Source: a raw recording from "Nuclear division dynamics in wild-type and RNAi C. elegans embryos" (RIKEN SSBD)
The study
A collection of 3D time-lapse DIC recordings of early C. elegans embryos, either wild type or with one gene silenced by RNAi, made to measure nuclear division dynamics. Nobody chose this recording for what it shows, so it may be uneventful.

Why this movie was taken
It is one of the wild-type (N2) recordings, with no gene silenced. Imaging is label-free DIC: there is no fluorescent marker, and grey levels reflect optical relief and texture, not the amount of any molecule. The six panels are six focal planes of the same embryo, 3.5 µm apart, in reading order (three above, three below), so a nucleus can pass from one panel to the next, and the gaps between planes are not seen. There are 180 frames, 40 s apart, from 0 to 119.3 min; time zero is the start of recording, and time since fertilisation is not recorded. Scale is 0.158 µm per pixel. Anterior is not marked. Each frame was shrunk and divided by its median brightness, so overall brightness changes between frames are not informative. In this copy 19 frames are missing and appear black; these are not biological events.

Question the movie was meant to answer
When and where do nuclei divide in an untreated early embryo, and how are they positioned over time?

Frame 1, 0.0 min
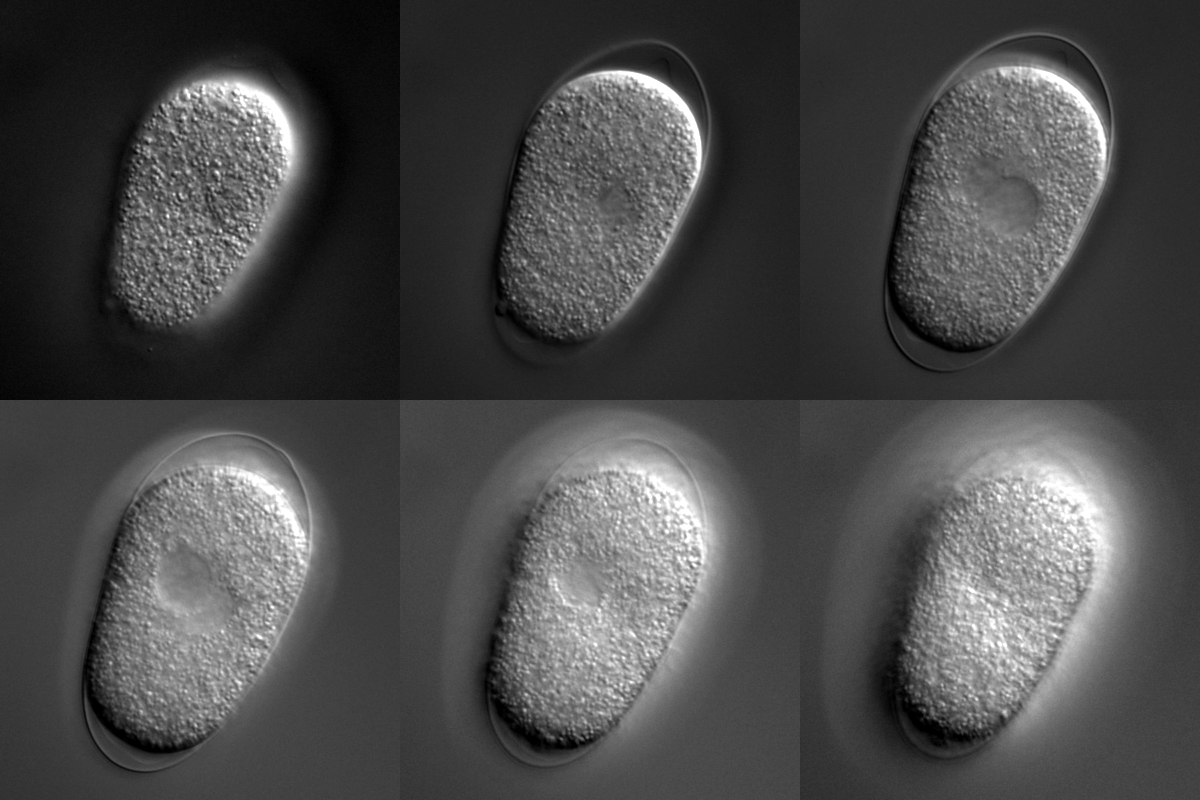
This is a one-cell *C. elegans* embryo, a fertilised egg inside a stiff eggshell, with fluid-filled gaps at both poles. Its cytoplasm is packed with yolk and lipid granules that give the rough DIC texture. Nuclei and spindles exclude those granules, so they appear as smooth areas without any label.

From other work, the sperm brings in the centrosomes and sets the posterior pole, and PAR proteins then polarise the cortex. Microtubules and dynein bring the egg and sperm pronuclei together, then centre and rotate the pair with its centrosomes. Cortical pulling later shifts the spindle toward the posterior, so the zygote divides into a larger AB and a smaller P1. The recording asks when and where such nuclear divisions happen when no gene is silenced.

Here the zygote is undivided, with no cleavage furrow. Two smooth, granule-free areas lie side by side near mid-length, one clearest in the second and third planes and the other in the fourth and fifth. They are most likely the two pronuclei, already met and stacked obliquely in depth. Their fairly distinct rounded outlines suggest that the envelopes are still largely intact, so the first mitosis is probably minutes away. One frame cannot show whether the pair is still centring or rotating, nor which pole is anterior.

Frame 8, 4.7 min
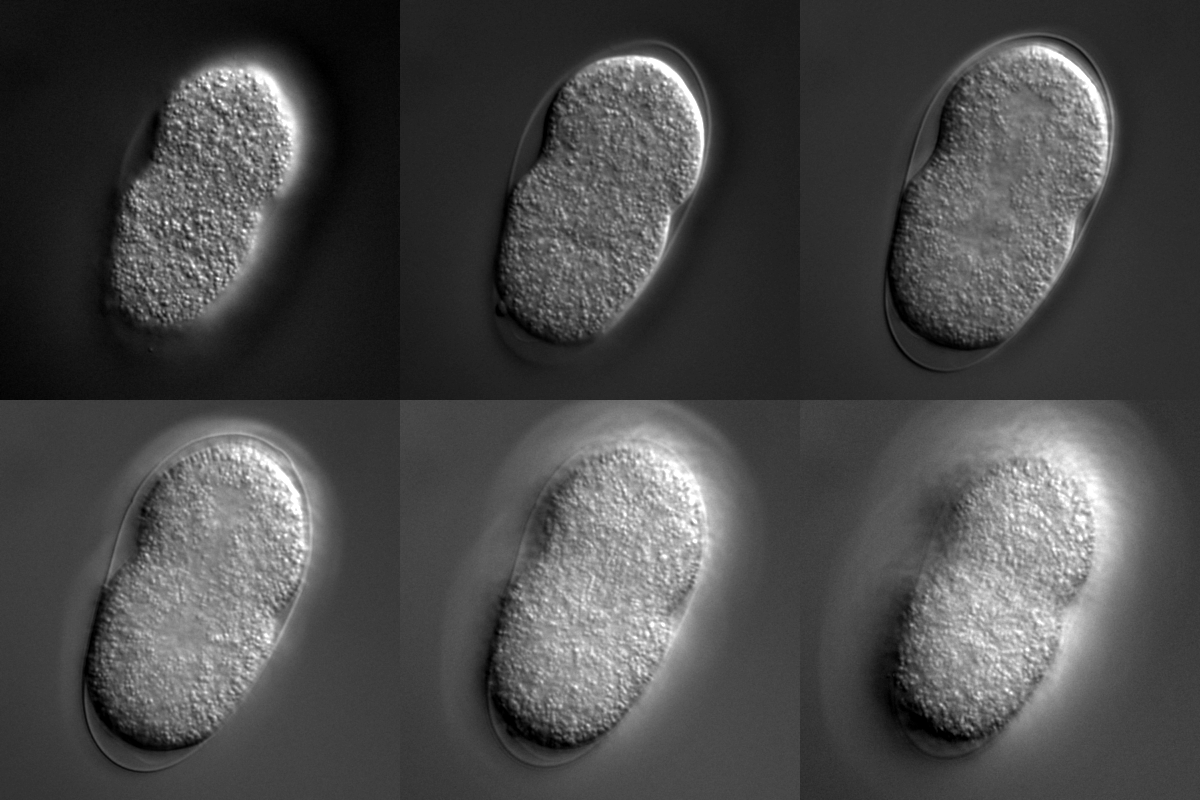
The zygote has gone through its first mitosis and is now cleaving. The pronuclear outlines fade by 1.3 min and are gone by 2.7 min, which fits nuclear envelope breakdown: granules can now reach the former nuclear space, and the spindle takes over. Chromosomes are not resolved, so anaphase onset is inferred, probably near 3 to 4 min.

The cortex begins to indent at 4.0 min, and 40 s later a furrow cuts in from both sides. From other work, the spindle midzone and asters activate RhoA, which drives an actomyosin ring. As the waist narrows, cytoplasm is pushed poleward, and the upper end expands into its fluid gap.

Two smooth areas linked by a pale band mark the spindle poles and their asters, which exclude granules. The upper area lies closer to its pole, and the upper half is narrower. The upper end is therefore probably posterior, the future P1. A small polar-body-like particle at the lower end agrees.

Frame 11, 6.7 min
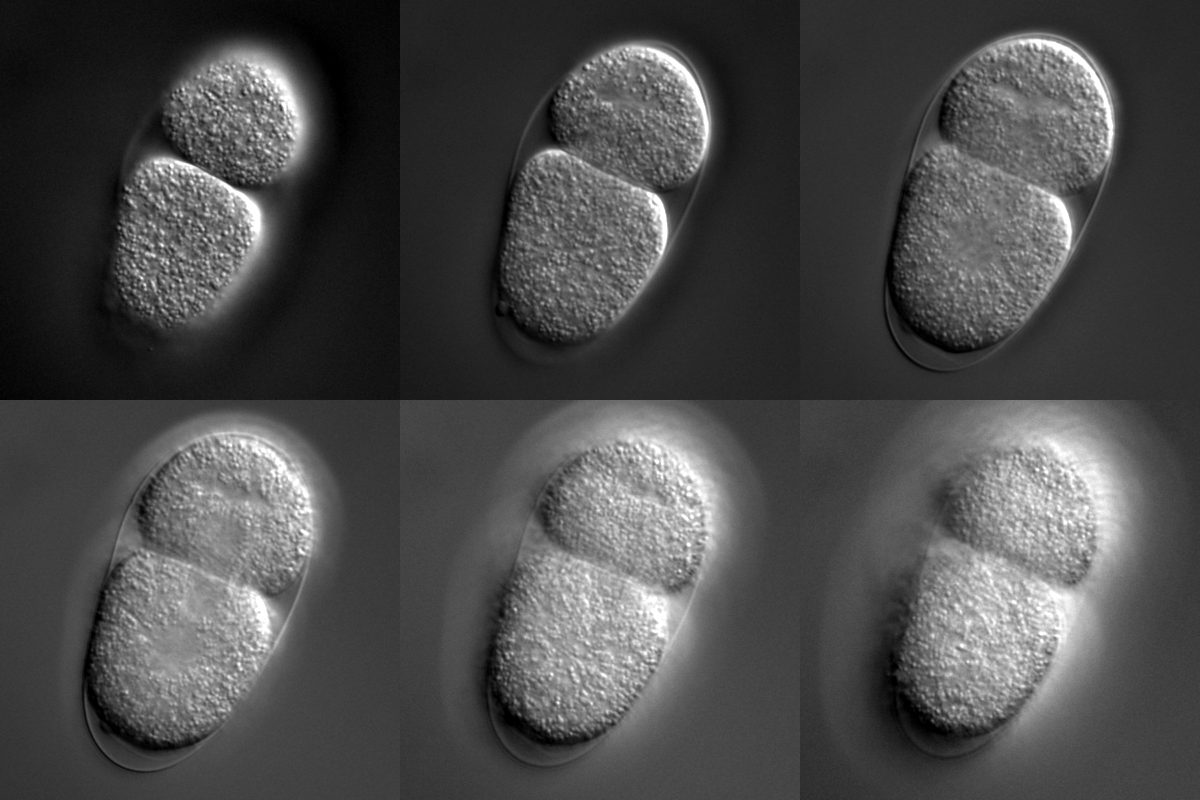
The zygote has become two cells: the furrow was almost closed at 6.0 min, when the third plane still showed a narrow central gap where the spindle midzone passed through, and by 6.7 min a continuous boundary separates the cells in the middle planes. Actomyosin ring closure, with new membrane added behind it, probably accounts for this speed. Final abscission cannot be resolved here. The lower cell is larger, which fits AB, and the upper one fits P1.

The two spindle poles now differ. In P1 the granule-free zone has spread into a thin band lying crosswise to the embryo's long axis, faint at 6.0 min and sharp in several planes at 6.7 min, while AB keeps a rounder clear area. From other work, stronger posterior cortical pulling, through GPR-1/2, LIN-5 and dynein, flattens the posterior centrosome into a disc as the spindle disassembles. This strengthens the reading that the upper end is posterior.

Faint smooth patches between each aster and the new boundary are probably where daughter nuclei are reforming, but no nuclear outline is distinct yet.

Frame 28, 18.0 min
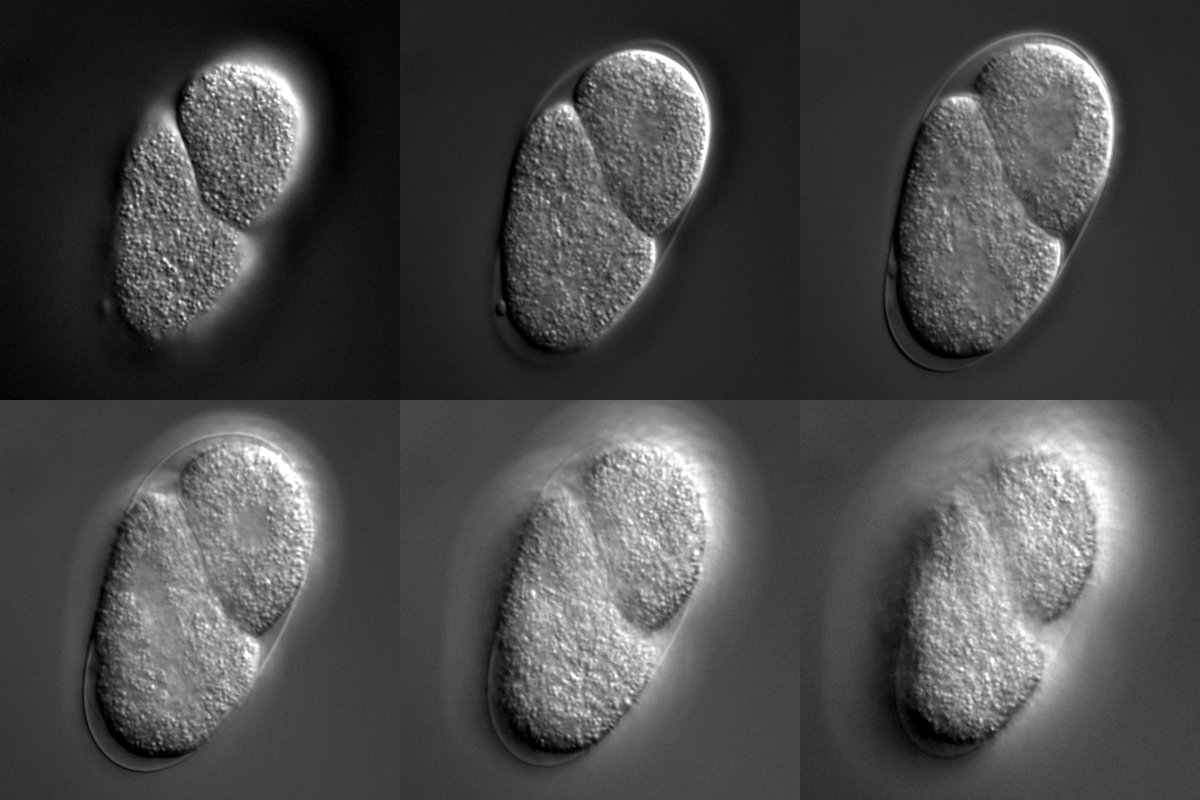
AB and P1 have passed through one short interphase and entered mitosis out of step, AB first. Both nuclei had reformed by 8.7 min and swelled into clear, granule-free discs by 14.0 min, as chromatin decondensed and nuclear import filled them. AB's outline is indistinct by 16.0 min, when P1's is still sharp, so AB's envelope broke down first. At 18.0 min P1's clear area has blurred, suggesting that P1 is now following. From other work, this lag of about two minutes depends on PAR polarity: AB receives more PLK-1 and CDC-25, while a replication checkpoint delays P1 more.

AB has changed shape within two minutes. It is stretched along one flank of P1, with smooth areas toward its two ends, probably the poles of an anaphase spindle. AB's spindle forms crosswise, then skews because the eggshell leaves too little width. The end beside P1 is therefore probably the future ABp, which would make that flank dorsal. P1 has been pushed aside and the AB–P1 boundary is now steeply tilted. AB's cleavage is not yet complete.

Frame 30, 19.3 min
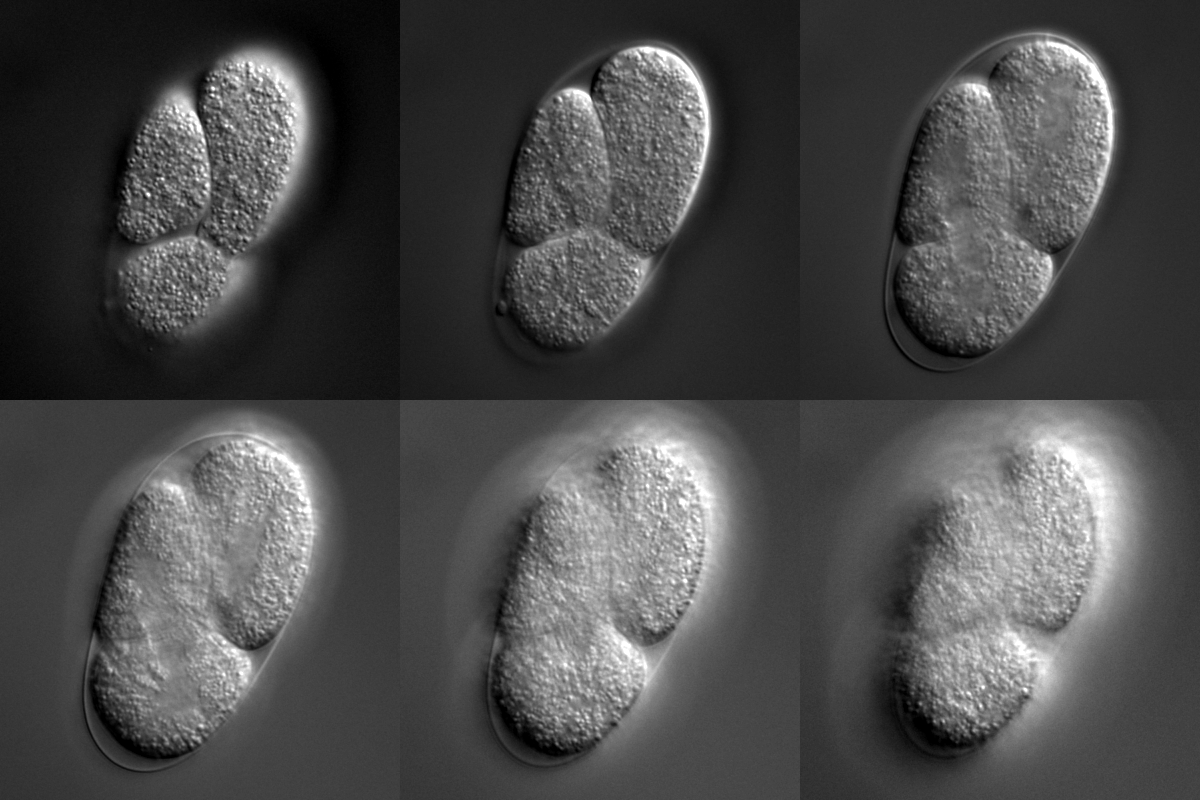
AB is now dividing, so the embryo is close to three cells while P1 remains undivided. At 18.7 min AB's cortex indents on its outer flank, opposite the notch where P1's anterior tip sits. By 19.3 min a boundary crosses AB in the two planes nearest one face, and one is also suggested in the deepest plane. In the third and fourth planes the daughters still share cytoplasm between the furrow tips, as expected if a contracting actomyosin ring has left a central bridge around the spindle midzone. Smooth areas in each half support the earlier anaphase reading.

The daughter beside P1 is probably ABp, the other ABa. P1 has lengthened along ABp's flank, and its tip now touches ABa. Its clear zone is also drawn out along P1's long axis, which fits a spindle aligned anterior–posterior. Squeezing by ABp and early spindle elongation could both stretch P1, but without a furrow or resolved chromosomes, anaphase in P1 is not established.

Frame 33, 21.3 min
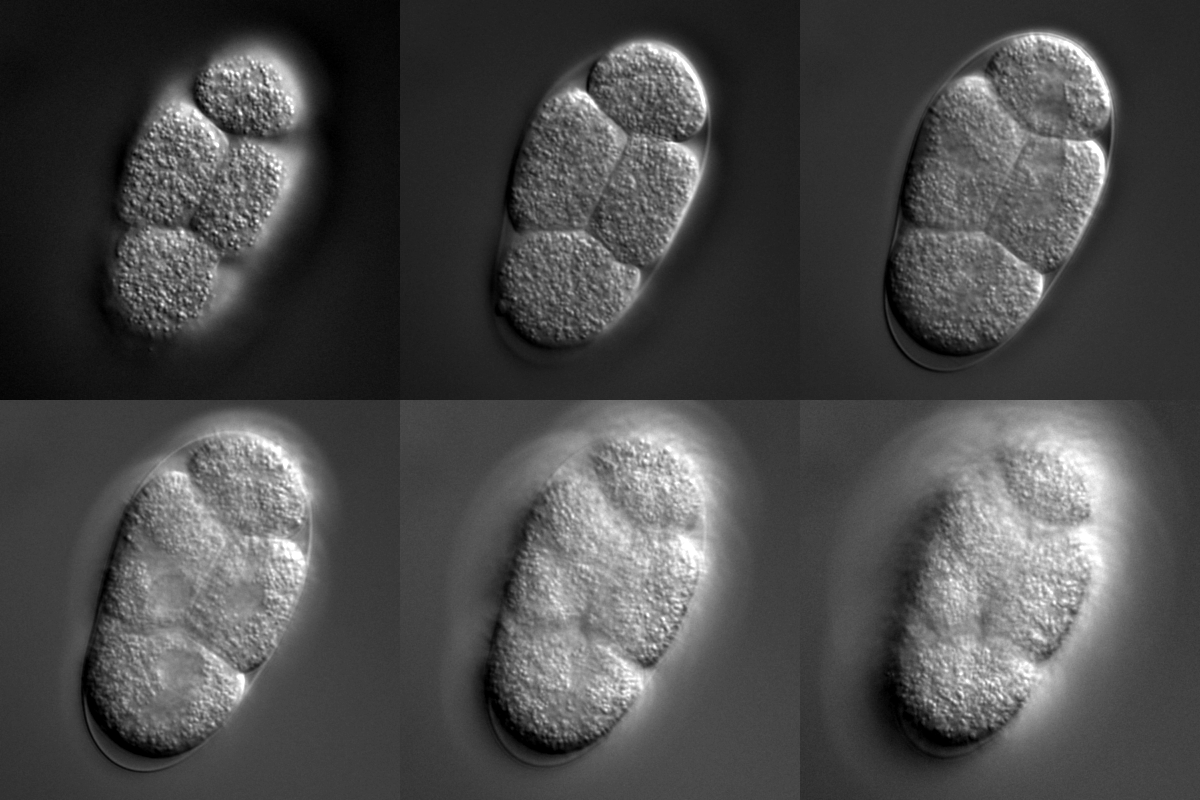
The embryo has reached four cells: AB's cleavage has closed, and P1 has divided along the anterior–posterior axis. At 20.0 min P1 was still one elongated cell with a drawn-out clear zone; by 21.3 min a boundary separates it into EMS, beside ABa and ABp, and P2 at the posterior end. P1 was therefore probably already in anaphase by 20.0 min. Its furrow came 1.3 to 2.6 min after AB's, so the lag was carried through to cytokinesis.

P2 looks somewhat smaller than EMS, as expected from posterior spindle displacement. The cells pack into a rhombus in which ABp touches P2 but ABa does not, and ABp lies opposite EMS, supporting the dorsal assignment. From other work, P2's APX-1 activates GLP-1/Notch in ABp through this contact, while P2 polarises EMS through Wnt and Src signals.

Smooth areas in ABa, ABp and EMS, and near P2's new boundary, are probably reforming nuclei, possibly with residual asters; ABa's is the roundest.

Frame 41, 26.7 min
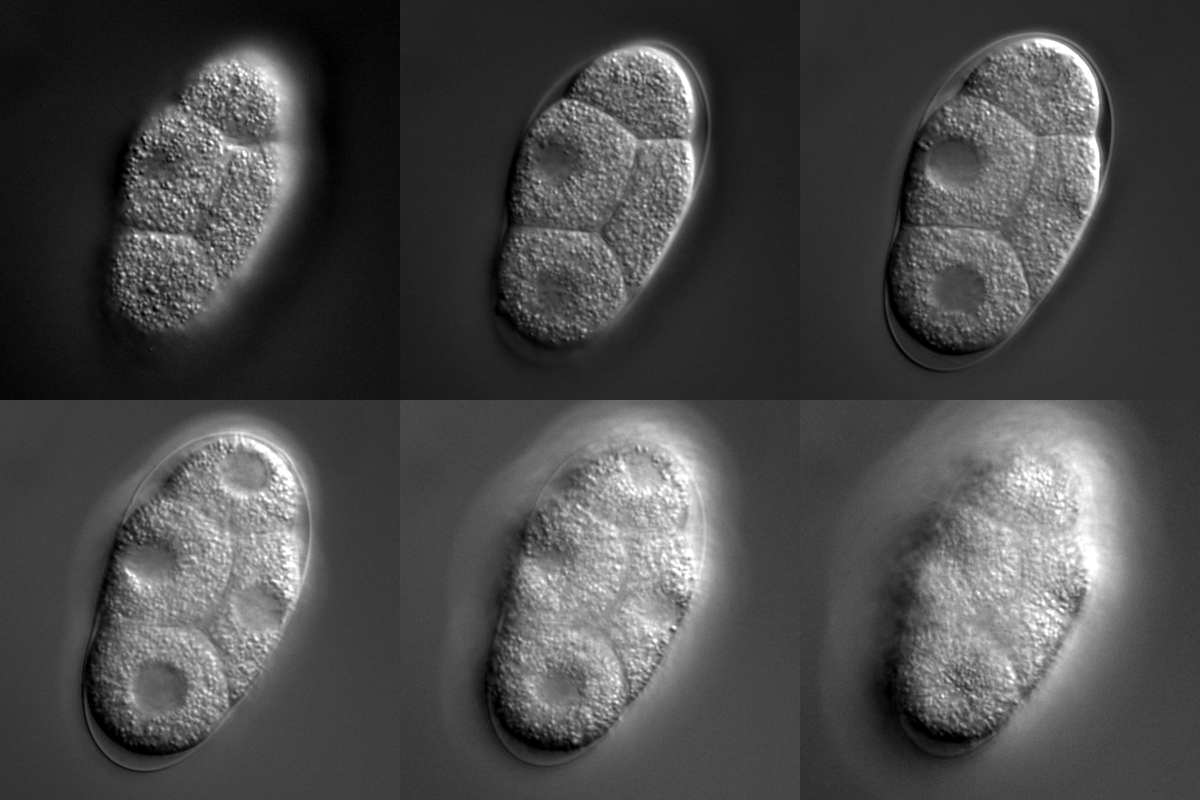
The four cells are in interphase, rebuilding their nuclei and settling against one another before the next round of division. ABa's and ABp's nuclei are distinct by 23.3 min, and EMS's and P2's by 24.7 min. The AB daughters' nuclei now look largest, which fits their earlier mitotic exit and continuing nuclear import; unequal cell size may contribute. All four outlines persist, so no envelope breakdown is evident. ABp's nucleus lies toward the outer dorsal flank, probably positioned by microtubules and motors.

Cell shapes change most between 24.7 and 26.7 min. P2 loses its rounded outline and notches as it flattens against ABp and EMS, broadening the P2–ABp contact that can carry Notch signalling. ABa and ABp bulge into EMS, which becomes narrower and curved. The AB daughters may have stiffer cortices as they approach mitosis, while adhesion, probably including HMR-1/E-cadherin, spreads contacts inside the confining shell; neither force is measured here.

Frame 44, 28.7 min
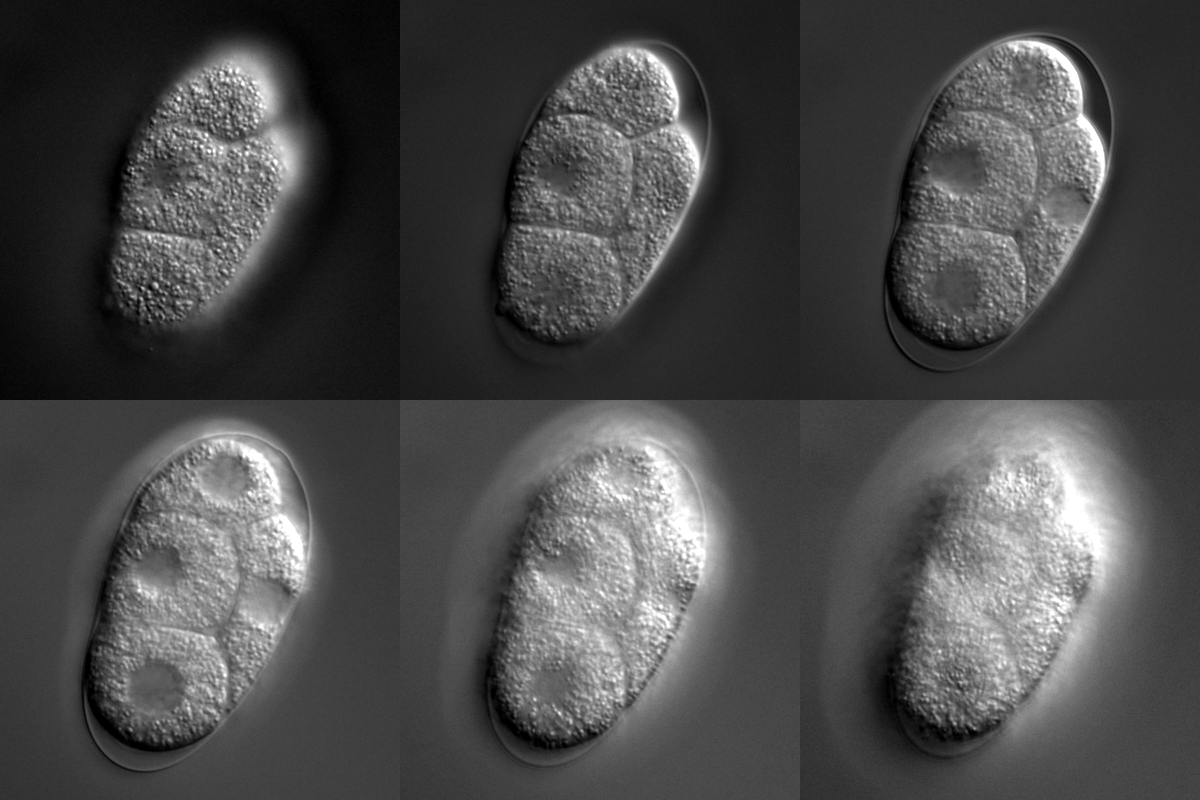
ABp and ABa are probably entering mitosis, still ahead of EMS and P2. At 28.0 min both AB nuclei are crisp discs, but 40 s later ABp's outline is softer and irregular in every plane that held it, and ABa's is starting to lose its edge. This fits late prophase or the onset of envelope breakdown, when granules begin to enter the nuclear space. EMS and P2 keep recognisable nuclei. No spindle is resolved yet.

P2 has meanwhile shifted dorsally over ABp. The dorsal gap between them has closed and their contact has flattened, while P2 has drawn away from the shell on the ventral side, leaving a notch where it meets EMS. EMS now bulges outward there, and its nucleus has come up one plane, from the fourth and fifth to the third and fourth. Adhesion to ABp and higher cortical tension in P2 and EMS probably drive this, though a slight roll of the cells within the shell could contribute.

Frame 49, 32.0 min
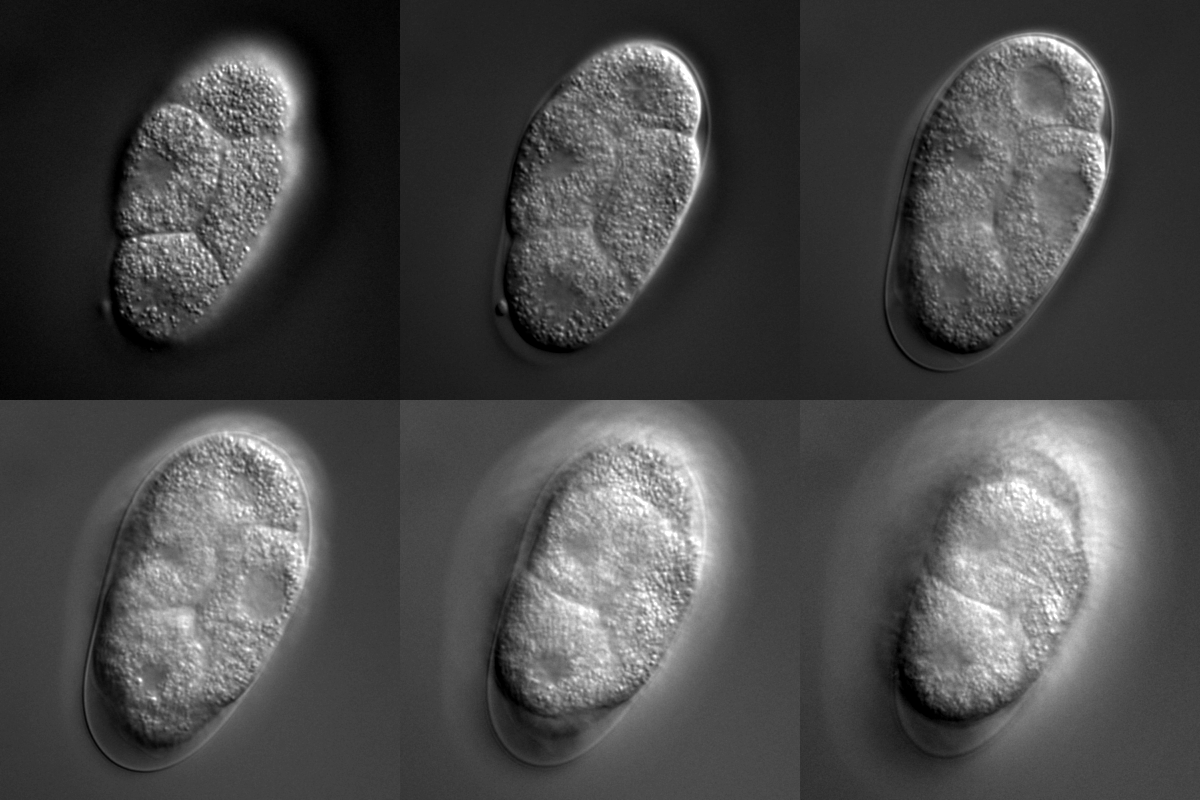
ABa and ABp are dividing together along the depth axis, the embryo's future left–right axis, while EMS and P2 keep recognisable nuclei. The AB nuclear outlines disperse by 30.0 min, confirming mitotic entry. By 30.7 min both cells press closer to the near and far faces, and smaller clear areas, probably spindle poles, lie in shallow and deep planes, so anaphase was probably under way. By 32.0 min separate rounded ends fill the first and last planes, while the middle profiles shrink and blur. That fits furrows pinching across the depth axis, though closure is not established.

In both cells the first-plane end lies more anterior than its deep partner. From other work, actomyosin-driven chiral skewing moves the left daughters anteriorly; if the first plane is nearest the viewer, this is that skew.

P2 and EMS spread into the space the furrows vacate, and P2 nearly fills the posterior gap, probably through displacement by the dividing AB cells.

